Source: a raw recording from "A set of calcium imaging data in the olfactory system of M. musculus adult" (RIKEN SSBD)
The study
Two-photon GCaMP imaging of the adult mouse olfactory system, from sensory neurons to mitral/tufted (M/T) cells, comparing activity during nasal airflow and during odors at several dilutions. Narrow strips were scanned at about 28 Hz to follow single sniff cycles.

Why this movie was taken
It is one odor trial of a series. A tracheotomized living mouse receives artificial sniffing (one cycle per 0.6 s, inferred) and acetophenone 1:100 (from the file label) for 12 s. Onset at about 55 s is inferred from signals in sampled trials, not recorded, so the end would be near 67 s. GCaMP3, brighter when calcium rises, is in M/T cells (dendrites in glomeruli, inferred). Both panels show the same 509 x 24 µm strip. Top: gray fluorescence. Bottom: dF/F against the mean of 48-53 s; black no change, red +30%, yellow +80%, white +150% or more, blue -25%, cyan -50%. 264 frames, 0.106 s apart, each the mean of 3 scans, cover 48.0-75.9 s of an 81 s recording. Blur smooths fine detail; motion and bleaching are uncorrected.

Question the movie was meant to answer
Does M/T cell calcium change around the odor period, where along the strip, in which direction, and with what relation to the sniff cycle?

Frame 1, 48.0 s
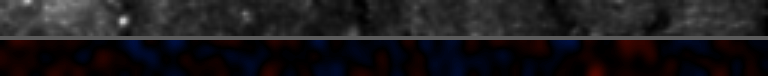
The strip crosses the olfactory bulb of a living mouse, where mitral and tufted (M/T) cells carry GCaMP3, probably seen here mainly as their dendritic tufts within glomeruli. In the mouse, sensory neurons expressing the same odorant receptor converge on the same few glomeruli, where they release glutamate onto M/T dendrites. Depolarization and spikes then let calcium in, while periglomerular and granule cells inhibit the same M/T cells, so an odor can raise calcium in some and lower it in others. Because airflow alone can also drive sensory neurons, perhaps mechanically, M/T cells may follow each sniff without odor. Tracheotomy separates breathing from nasal flow, so the artificial sniff sets that rhythm, and acetophenone will test how odor changes it.

About 7 s before the inferred odor onset, the M/T cells are at baseline. Resting fluorescence is uneven, with one end of the strip brighter and a compact bright spot nearby that could be a small soma or a process in cross-section. Calcium deviations are weak, patchy and of both signs, with no glomerulus-sized region rising or falling as a unit. Photon noise or slight tissue motion could produce this mottling, and one frame cannot show whether the cells are following the sniff cycle.

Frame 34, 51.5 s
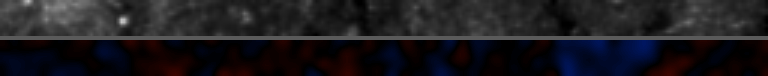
M/T cells in two neighboring territories at the dimmer end of the strip are already changing their calcium before the inferred odor onset, each on its own schedule. In the territory at the very end, GCaMP3 rises by about 14% at 48.7-49.0 s, returns to baseline by 49.4 s and dips by about 5% at 50.3 s. The territory beside it peaks later, near +11% at 50.0 s, then falls as a block to about -8% at 51.0-51.2 s and recovers only partly by 51.5 s. Each changes evenly across its own width, and dark gaps border both, so each is probably one glomerulus whose M/T dendrites share sensory input and local inhibition. Tissue motion or photon noise would not easily produce such bounded, staggered changes, unlike the earlier mottling.

Spontaneous bursts or drive from airflow could cause these swings. The dips need not mean inhibition, because the reference averages over this same period. Both swings last a second or more, so they are slower than one sniff cycle. The rest of the strip shows only weak flicker.

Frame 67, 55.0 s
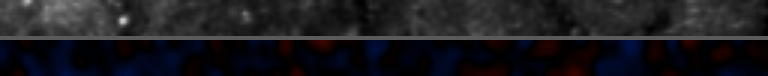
The M/T cells return to a quiet baseline and show no odor response by the inferred onset at 55 s. In the territory that dipped as a block, GCaMP3 is back to baseline by 52.0 s. The dip was therefore brief: calcium entry probably resumed after a short lull in firing or pulse of local inhibition, though the cause is not visible.

The stretch between the compact bright spot and the mid-strip gap briefly gains calcium as a unit, reaching about +6% at 53.5 s and fading by 54.0 s. Both of its halves rise together, so noise is unlikely and a weak shared burst is probable. The very end dips by about 7% at 53.0 s and recovers within a few frames.

Across the baseline, the brighter end and the territory past the gap also carry a ripple of only about 1-2% at the sniff rate. Airflow alone could drive it, as sensory neurons respond to air pressure in other work [PMC8007577]. However, the tissue shifts by well under a micron at the same rate, so motion could contribute. If acetophenone has just begun, it has not yet driven detectable calcium entry; the onset time is also uncertain.

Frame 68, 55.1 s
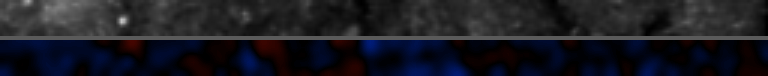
The M/T cells still show no clear odor response 0.1 s later, around the inferred onset. The only candidate change is in a glomerulus-sized territory just past the mid-strip dark gap, on the side toward the dimmer end. There GCaMP3 goes from mixed, near-baseline values to slightly below baseline across most of the patch. The rest of the strip keeps its weak flicker of both signs.

If real, the dip could be calcium clearing between sniffs or a brief pause in firing from local inhibition. However, GCaMP3 usually decays over several hundred milliseconds, so a patch-wide drop within one frame is more likely noise or a small tissue shift. Faint rises just across the gap, and dark gaps that look slightly different toward the dimmer end, fit such a shift. A sniff-linked or odor-evoked change would have to persist over the next few frames or recur about 0.6 s later.

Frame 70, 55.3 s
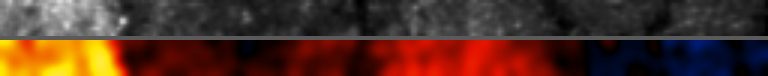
M/T cells in the putative glomerulus at the brighter end respond strongly, and a second one past the mid-strip gap follows about 0.1 s later. In the first, GCaMP3 climbs from baseline to roughly +20% at 55.2 s and about +50-85% at 55.3 s, stopping sharply beside the compact bright spot. The second is near baseline at 55.2 s, then rises by about 25% as a block. Landmarks hold their positions, so calcium entry explains this better than motion.

Acetophenone probably now excites sensory neurons, whose glutamate depolarizes these dendrites. The earlier, larger rise could reflect more sensitive receptors or weaker early inhibition. Onset was inferred from such signals, so timing alone cannot prove an odor cause, but no earlier territory-wide swing exceeded about 14%.

The faint rise between them, about +8%, could be weaker activation or out-of-focus light. The two dimmer-end territories stay near or slightly below baseline, so the drive is selective so far. The mid-strip dip at 55.1 s did not persist and was probably noise.

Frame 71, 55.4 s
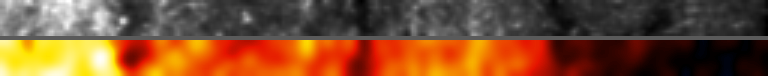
M/T cells in the stretch between the compact bright spot and the mid-strip gap now join the response, about 0.1-0.2 s behind the brighter-end glomerulus. There GCaMP3 jumps from near baseline to roughly +30-60% in one frame, while the territory past the gap climbs more modestly, from about +30% to +40-60%, and the brighter end reaches about +80-130%. The late stretch rises more steeply than its neighbor, so it probably has a real delay and is not just a weaker copy. Higher-threshold sensory input or brief early inhibition could cause this, though GCaMP3 lag blurs exact spike timing.

The gap and a small patch beside the bright spot rise less than the tissue around them, which favors separate dendritic territories and makes the out-of-focus light suggested earlier unlikely as the main cause. The two dimmer-end territories only return to about baseline, so recruitment is broad but still selective. All of this fits within one sniff, so sniff locking remains untested.

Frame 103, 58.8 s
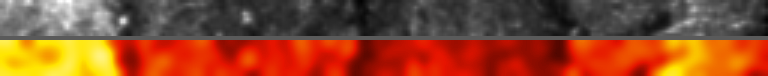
M/T cells in all five putative glomeruli are now recruited, and three of them pulse at about the sniff rate from the first cycles while the odor is presumably on. Past the mid-strip gap, GCaMP3 peaks about every 0.6 s, near +75% at 56.7 s and +56% at 58.4 s, and falls to about +30-40% between peaks. The brighter end swings in step, with peaks easing from about +140% to +118%. Each inhalation probably brings a volley of glutamate, and calcium partly clears before the next. Without a sniff trace, this locking is inferred.

The stretch beside the bright spot also pulses, but peaks about 0.3 s later, roughly opposite to those two. Its highest peak is about +118% at 56.4 s, and it then sinks to about +33% by 58.8 s. Slower recruitment or inhibition early in each sniff could shift it. In other mice, tufted and mitral cells prefer different sniff phases [PMC7378796], but cell type is not visible here.

The inner dimmer-end territory reaches about +80% at 56 s and falls to +35-40%. The very end joins about a second after the others, reaches +50% by 56.9 s, and rises again to about +53% at 58.8 s. The selectivity in my last note was therefore largely delay, perhaps from higher-threshold input or early inhibition.

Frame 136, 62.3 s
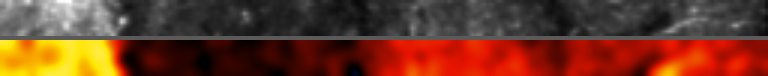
M/T cells in neighboring putative glomeruli now diverge while the odor is presumably still on: two keep a strong sniff-rate pulse, while a third loses its response. Past the mid-strip gap, GCaMP3 still swings between about +20-25% and +45-55% every 0.6 s, and the brighter end swings in step between about +70-85% and +100-114%. Inhalation-timed sensory input therefore probably persists in both.

In the stretch beside the compact bright spot, calcium declines from about +33% to near +5% by 61.8-62.3 s, and its own out-of-phase ripple shrinks with it. This decline lasts about 3 s, longer than GCaMP3's own decay should take, so calcium entry probably wanes gradually through adaptation or growing inhibition.

Calcium in the inner dimmer-end territory drops from about +30% to +15% between 60.0 and 60.5 s, then partly recovers to about +25% by 62.2 s. The very end settles near +20-30%, with one oblique process staying higher, and it tends to peak when the pulsing neighbors are at their troughs, as at 59.5, 61.8 and 62.3 s. Bleaching or focal drift would not easily produce these opposite changes. A later sensory input or inhibition locked to the sniff could set this different phase.

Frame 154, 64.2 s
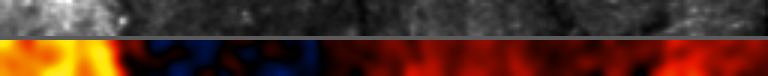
M/T cells in two putative glomeruli keep pulsing at about the sniff rate while the odor is presumably still on. Past the mid-strip gap, GCaMP3 rises to about +42-47% and falls to about +15-22% in each of three cycles, peaking near 62.6, 63.3 and 63.8 s. The brighter end swings in step, between about +65-73% and +100-103%. Sensory input probably arrives with each inhalation, and calcium partly clears between them. Without a sniff trace, locking is inferred.

Troughs sink by only about 7-8 percentage points in both, so the drive declines little over these cycles. The very end weakens to about +15% and then regains about +29% at 64.0 s, as its pulsing neighbors fall. Its smaller rises near 62.9 and 63.5 s also come between their peaks, which supports a later sniff phase there. The inner dimmer-end territory drifts from about +20-25% to +6% by 63.6 s, then regains slightly, without a clear alternation.

Beside the bright spot, calcium settles at baseline, which could reflect inhibition balancing weak input or merely lost drive.

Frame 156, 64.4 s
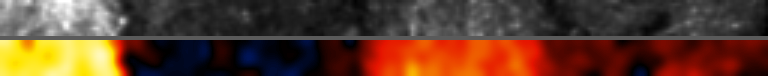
M/T cells past the mid-strip gap fill with calcium again in a single upstroke lasting about 0.2 s, while those at the dimmer strip's very end lose it. Past the gap, GCaMP3 climbs as a block from about +15% to +27% at 64.3 s and +42% at 64.4 s, with sharp borders on both sides. The brighter end rises with it, from about +65% to +97%. Its half-rise comes only about 0.03 s earlier, so the 0.1 s lead at onset does not recur, and the two glomeruli are driven almost together. Inhalation-timed glutamate release probably drives both.

Meanwhile the very end drops from about +28% at 64.1 s to +14% by 64.3 s. Landmarks stay put, so a shared motion artifact is unlikely. These M/T cells may therefore fire at a different sniff phase, through later sensory input or inhibition, in line with their earlier rises between the neighbors' peaks. Beside the bright spot, calcium stays at or slightly below baseline, so this cycle adds no detectable calcium there.

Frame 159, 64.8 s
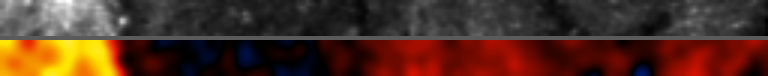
M/T cells past the mid-strip gap now clear most of the calcium they gained in the last upstroke, completing one pulse of about half a second. GCaMP3 there falls steadily across the whole territory, from about +42% to +35% at 64.5 s, +27% at 64.7 s and +17% by 64.8 s. Glutamate release probably ends with the inhalation and firing pauses, perhaps helped by local inhibition, so pumps and buffers outpace calcium entry. More than half the signal is lost in 0.3 s, near GCaMP3's own speed, so firing may have stopped earlier than the signal suggests.

The brighter end declines in step but only from about +97% to +67%. These cells may keep some calcium entry between sniffs, but slow clearance of a larger load could leave the same residue.

The very end hardly changes, moving between about +13% and +17%, so this cycle neither clearly supports nor excludes a later sniff phase there. Beside the bright spot, calcium stays near baseline.

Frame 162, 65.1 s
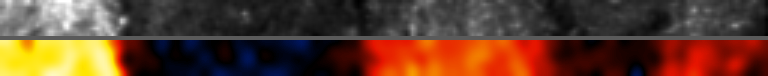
M/T cells past the mid-strip gap take in calcium again about 0.6-0.7 s after the previous upstroke, so this pulse recurs at about the sniff rate. GCaMP3 there stays in its trough through 64.9 s, then jumps as a block from about +16% to +36% at 65.0 s, and more slowly to +42% at 65.1 s. The steep start suggests a synchronized glutamate volley with inhalation. This peak matches the last one, so the drive has not yet weakened here.

The brighter end rises again to about +98%, edging up by 64.9 s, but its half-rise leads by only about 0.01-0.02 s, so the two glomeruli are effectively recruited together in each sniff. The inner dimmer-end territory slips instead from about +8% to near baseline, so the drive is not shared across the gap between them; lateral inhibition or slow decay could explain this.

The very end barely moves at 65.0 s and edges up by 65.1 s, too little in this cycle to test its proposed later phase. Beside the bright spot, calcium stays at or just below baseline.

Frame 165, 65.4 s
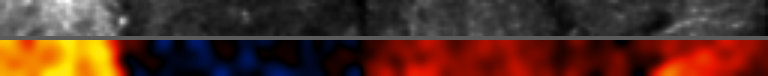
M/T cells past the mid-strip gap clear their calcium again, ending this pulse on nearly the same schedule as the last. GCaMP3 there loses about a quarter of its gain by 65.2 s, then falls across the whole territory to about +18% by 65.4 s. Firing probably pauses once inhalation-driven glutamate release ends, so pumps and buffers outpace entry. The brighter end falls in step, but only to about +55-80%, again consistent with some calcium entry between sniffs or incomplete decay.

The very end moves the opposite way, mostly along one oblique process that brightens from 65.2 s and reaches about +50-60% at its brightest by 65.3-65.4 s, while the outer edge hardly changes. Rising during its neighbors' fall, as it did near 64.0 s, favors a later sniff phase, perhaps in one dendrite rather than the whole glomerulus. Landmarks hold, but a slight focus shift could brighten so thin a process.

Beside the bright spot, calcium remains at or slightly below baseline.

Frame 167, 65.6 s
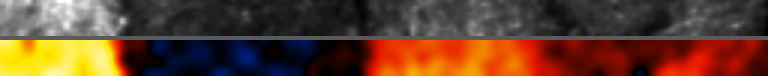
M/T cells past the mid-strip gap fill with calcium for a third time in this run, about 0.6 s after the previous upstroke, which strengthens the case for sniff-timed drive. GCaMP3 there rises only slightly by 65.5 s, then jumps as a block from about +24% to +46% at 65.6 s. This pulse is at least as large as the last two, so neither receptor adaptation nor inhibition is visibly weakening each inhalation's input here. The brighter end climbs more evenly, from about +64% to +77% at 65.5 s and +93% at 65.6 s, but any lead is only about 0.03 s.

At the very end, calcium along the oblique process falls from about +50-60% to +35-45% at its brightest, mostly by 65.5 s. This territory has now declined during three neighboring upstrokes, once only weakly, so a different sniff phase is more likely. The process stays visible, but a small recurring focus shift is still possible.

Beside the bright spot, calcium stays at or below baseline, so even this strong pulse does not spread there.

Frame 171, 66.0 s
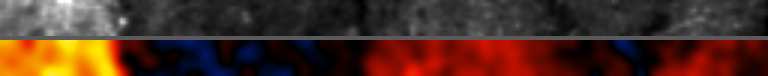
M/T cells past the mid-strip gap clear this pulse on much the same schedule as before, so each inhalation probably still drives a discrete burst of calcium entry. GCaMP3 there holds near its peak through 65.7 s, slips at 65.8 s, then drops across the whole territory to about +20% by 66.0 s. The brighter end also declines, mostly from 65.8 s, but keeps about +50-80%, as in earlier troughs.

The very end skips its expected turn. Its oblique process should have brightened again around 65.9-66.0 s, but this territory instead sinks from about +20% to +13%, alongside its neighbors. Its earlier rises between the neighbors' peaks still favor a later sniff phase, but one that does not drive every cycle, perhaps because the input is near threshold. Irregular bursts or slight focus shifts remain possible.

The inner dimmer-end territory also drifts from about +12% to near baseline, suggesting its drive is weak. Beside the bright spot, calcium stays at or just below baseline.

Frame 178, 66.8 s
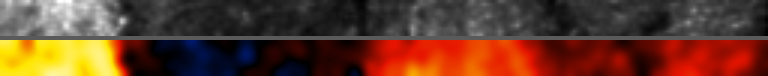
M/T cells past the mid-strip gap complete about their nineteenth pulse since the response began and start a twentieth, so their sniff-rate drive remains intact close to the inferred odor end. GCaMP3 there climbs across the territory from about +20% to +42% by 66.2 s, drains back to about +20% by 66.6 s, then jumps to +38% at 66.8 s. The brighter end swings in step but never averages below about +60%, as in earlier troughs.

At the very end, M/T cells again move oppositely: calcium slips to about +10% by 66.2-66.4 s, rises to +25% by 66.6 s, and eases slightly during the next upstroke. The rise spreads beyond the oblique process, weakening the focus-shift explanation. It comes about two sniffs after the last clear rise, so these cells appear to have a later sniff phase but skip some cycles, perhaps because late input is weak or inhibition varies.

Beside the bright spot, calcium remains at or slightly below baseline.

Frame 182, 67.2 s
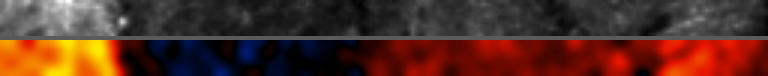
M/T cells past the mid-strip gap clear their twentieth pulse on the usual schedule, so nothing yet marks the inferred odor end near 67 s. GCaMP3 there holds near its peak through 66.9 s, then falls across the whole territory to about +15% by 67.2 s. The brighter end falls proportionally less, mostly after 67.0 s, to about +47-74%. Both match earlier troughs, so pumps and buffers are probably just outpacing calcium entry between inhalations. Whether odor drive has ended depends on the next upstroke, due around 67.4 s.

M/T cells at the very end again rise as their neighbors fall, reaching about +40-50% at the brightest part of the oblique process by 67.1-67.2 s. This comes about 0.6 s after their last rise, giving two consecutive opposed cycles and supporting a later sniff phase. However, the process becomes distinct again at 67.0-67.1 s, so a slight recurring focus shift could contribute.

Beside the bright spot, calcium remains at or slightly below baseline.

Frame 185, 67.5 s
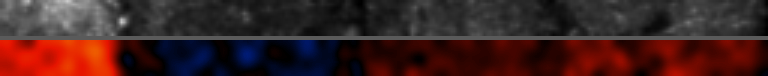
M/T cells now miss a sniff-timed pulse for the first time in this run, so the odor drive has probably ended, close to the inferred time. Past the mid-strip gap, an upstroke was due around 67.4 s, but GCaMP3 instead sinks from about +15-20% to +10% by 67.5 s. With no new glutamate volley, pumps and buffers keep clearing calcium. A late or skipped sniff could look the same, so the next cycle must confirm it.

The brighter end drains steadily from about +55-80% to +30-45%, below every earlier trough in this run. Its high troughs may therefore have been largely unfinished decay between pulses, with less calcium entry between sniffs than I suggested.

The very end falls from about +40-50% to +20-25%, but its proposed later rhythm would also fall now. The inner dimmer-end territory roughly holds near +15-20%. Beside the bright spot, calcium stays slightly below baseline, with no rebound yet.

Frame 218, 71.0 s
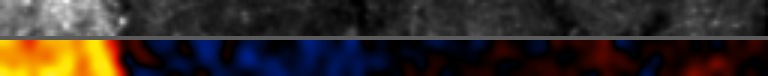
M/T cells in the brighter-end glomerulus resume sniff-rate pulses after missing one, while those past the mid-strip gap stay near baseline, so the inferred odor end splits them. At the brighter end GCaMP3 bottoms at about +17% at 67.8 s, climbs to +57% at 68.2 s, then pulses every 0.6 s with peaks near +72-78% and troughs that recover from +33% to about +45%. The peaks fall nearly where the odor-period rhythm predicts, so sniffing probably continued on the same clock. The rise stops at the same border, and the tissue has drifted by less than about half a micron, so motion is unlikely.

Residual odor on sensitive receptors, delivered with each inhalation, could renew calcium entry. Afterdischarge alone or a single release from inhibition would not obviously pulse, and airflow drove nothing comparable at baseline. A brief flow interruption as the odor switches off might explain the missing pulse, though flow was not recorded.

Past the gap, calcium reaches baseline by 67.8 s, and any remaining ripple is only about 1%, so its large pulses have ended. The inner dimmer-end territory rises to about +15% at 69.0-69.4 s, then fades. Calcium beside the bright spot slips from about -2% to -4% as its neighbors decay and stays there.

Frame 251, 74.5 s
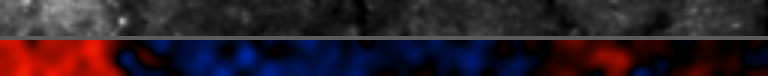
M/T cells in the brighter-end glomerulus slowly lose their prolonged after-response but still pulse with each sniff. GCaMP3 peaks recur about every 0.6 s and shrink steadily, from about +76% at 71.1 s to +55% at 72.9 s and +44% at 74.1 s, while troughs fall from about +45% to +24%. Calcium entry per inhalation is therefore waning over seconds, far longer than the sensor's own decay. Residual odor leaving the mucus fits this gradual, sniff-timed decline well. Adaptation could add to it, whereas afterdischarge or a brief rebound from inhibition would not obviously follow each sniff.

Past the mid-strip gap, calcium stays within a few percent of baseline, mostly just below, with no renewed odor-sized response. Beside the bright spot it holds about 5% below baseline. It sank abruptly as the odor response of its neighbors ended and has hardly changed since, which gradual bleaching does not easily explain; reduced spontaneous firing, lingering inhibition or loss of scattered light from active neighbors could.

The inner dimmer-end territory still fluctuates between about baseline and +16%, peaking near 72.0 and 73.0 s, and its neighbor reaches only about +8-9%, so weak local activity probably continues there.

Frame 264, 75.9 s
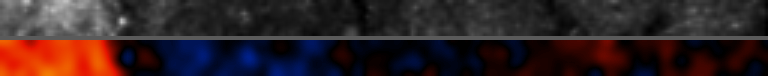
M/T cells in the brighter-end glomerulus are still taking in calcium with each sniff about 8-9 s after the inferred odor end. GCaMP3 there jumps from about +24% at 74.5 s to +48% at 74.7 s, falls to +26% at 75.1 s, rises to +40% at 75.3 s, dips to +21% at 75.7 s, then recovers to about +38% at 75.9 s. The rises come about every 0.6 s without a skipped cycle, so the inhalation rhythm still paces calcium entry. Each pulse is now only about half the size of those just after 68 s, so the drive is weaker but not gone.

Residual odor, delivered to sensitive receptors with each inhalation, probably sustains this. Afterdischarge alone would not obviously pulse, though increased sensitivity to airflow is possible.

Past the mid-strip gap, M/T cells stay near baseline without comparable pulses, so the strong persistent drive remains local. The inner dimmer-end territory fluctuates weakly, near +5-16%, and beside the bright spot calcium stays about 5% below baseline.

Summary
Sensory neurons that share an odorant receptor converge on common glomeruli, where glutamate drives M/T dendrites and local inhibition shapes their output. Before 55 s, the M/T cells showed small regional swings of up to about 14% and, in two territories, a 1-2% sniff-rate ripple that motion may partly explain. From 55.2 s, GCaMP3 rose first at the brighter end, about 0.1 s later past the mid-strip gap, then in the stretch between them, then in the inner dimmer-end territory, and about a second after the first at the very end.

Pulses at about 0.6 s began with the first cycles. Past the gap about 20 followed one another until 66.9 s, in step with the brighter end, probably as inhalations delivered glutamate and calcium cleared between them. The stretch beside the bright spot pulsed about 0.3 s later and fell to baseline by about 62-63 s. The pulse due around 67.4 s failed, so odor drive probably ended there. Cells past the gap stayed near baseline afterward, but the brighter end resumed pulsing from 68.2 s and was still doing so, more weakly, near 76 s.

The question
The movie answers this partly. Calcium clearly changes around the inferred odor period: it is near baseline at 48.0 s, and rises are widespread at 55.4 s, largest at the brighter end. All five territories rise at first. Later only the stretch beside the bright spot sits clearly below baseline, by about 5% at 75.9 s. Most of that drop came as the neighbors' response ended, so slow bleaching explains it poorly.

The sniff relation is strong in rate: the brighter end and the territory past the gap pulse together at 1.67 Hz, the inferred sniff rate, with less than about 0.03 s between their upstrokes. The stretch beside the bright spot, and less regularly the very end, peak 0.2-0.3 s later. Without a sniff trace, absolute phase is unknown. Three other trials with the same odor repeat the main time course, one of them a second later at both onset and end. Onset is inferred from such signals and no odorless trial is available, so this supports but cannot prove an odor cause.

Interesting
1. The brighter-end M/T cells miss one pulse near 67.4 s, then keep pulsing on nearly the same rhythm for 8-9 s, while cells past the gap do not resume comparable pulses. Residual odor on sensitive receptors could cause this. I am confident of the persistence, but not of the cause. Testing: record odor concentration and flow at the nostril, image sensory axon terminals, and vary concentration.

2. The stretch beside the bright spot joins 0.1-0.2 s late, peaks near +118%, pulses opposite to its neighbors, then fades to or below baseline during odor. Growing inhibition or receptor adaptation could explain the fading. The fading and the late phase are clear, but inhibition is a guess. Testing: image sensory input and M/T output together, block GABA receptors locally, and identify mitral and tufted cells, which lock to different sniff phases in other work [PMC7378796].

3. M/T cells at the very end often rise as their neighbors fall, as at 61.8, 64.0, 66.6 and 67.1 s, but skip the turn near 66.0 s. They probably prefer a later sniff phase without responding on every cycle. Confidence is moderate, because the rhythm stands above background here but is irregular, and focus shifts could contribute. Testing: average many recorded sniffs, vary sniff rate, and add a calcium-insensitive reference dye.

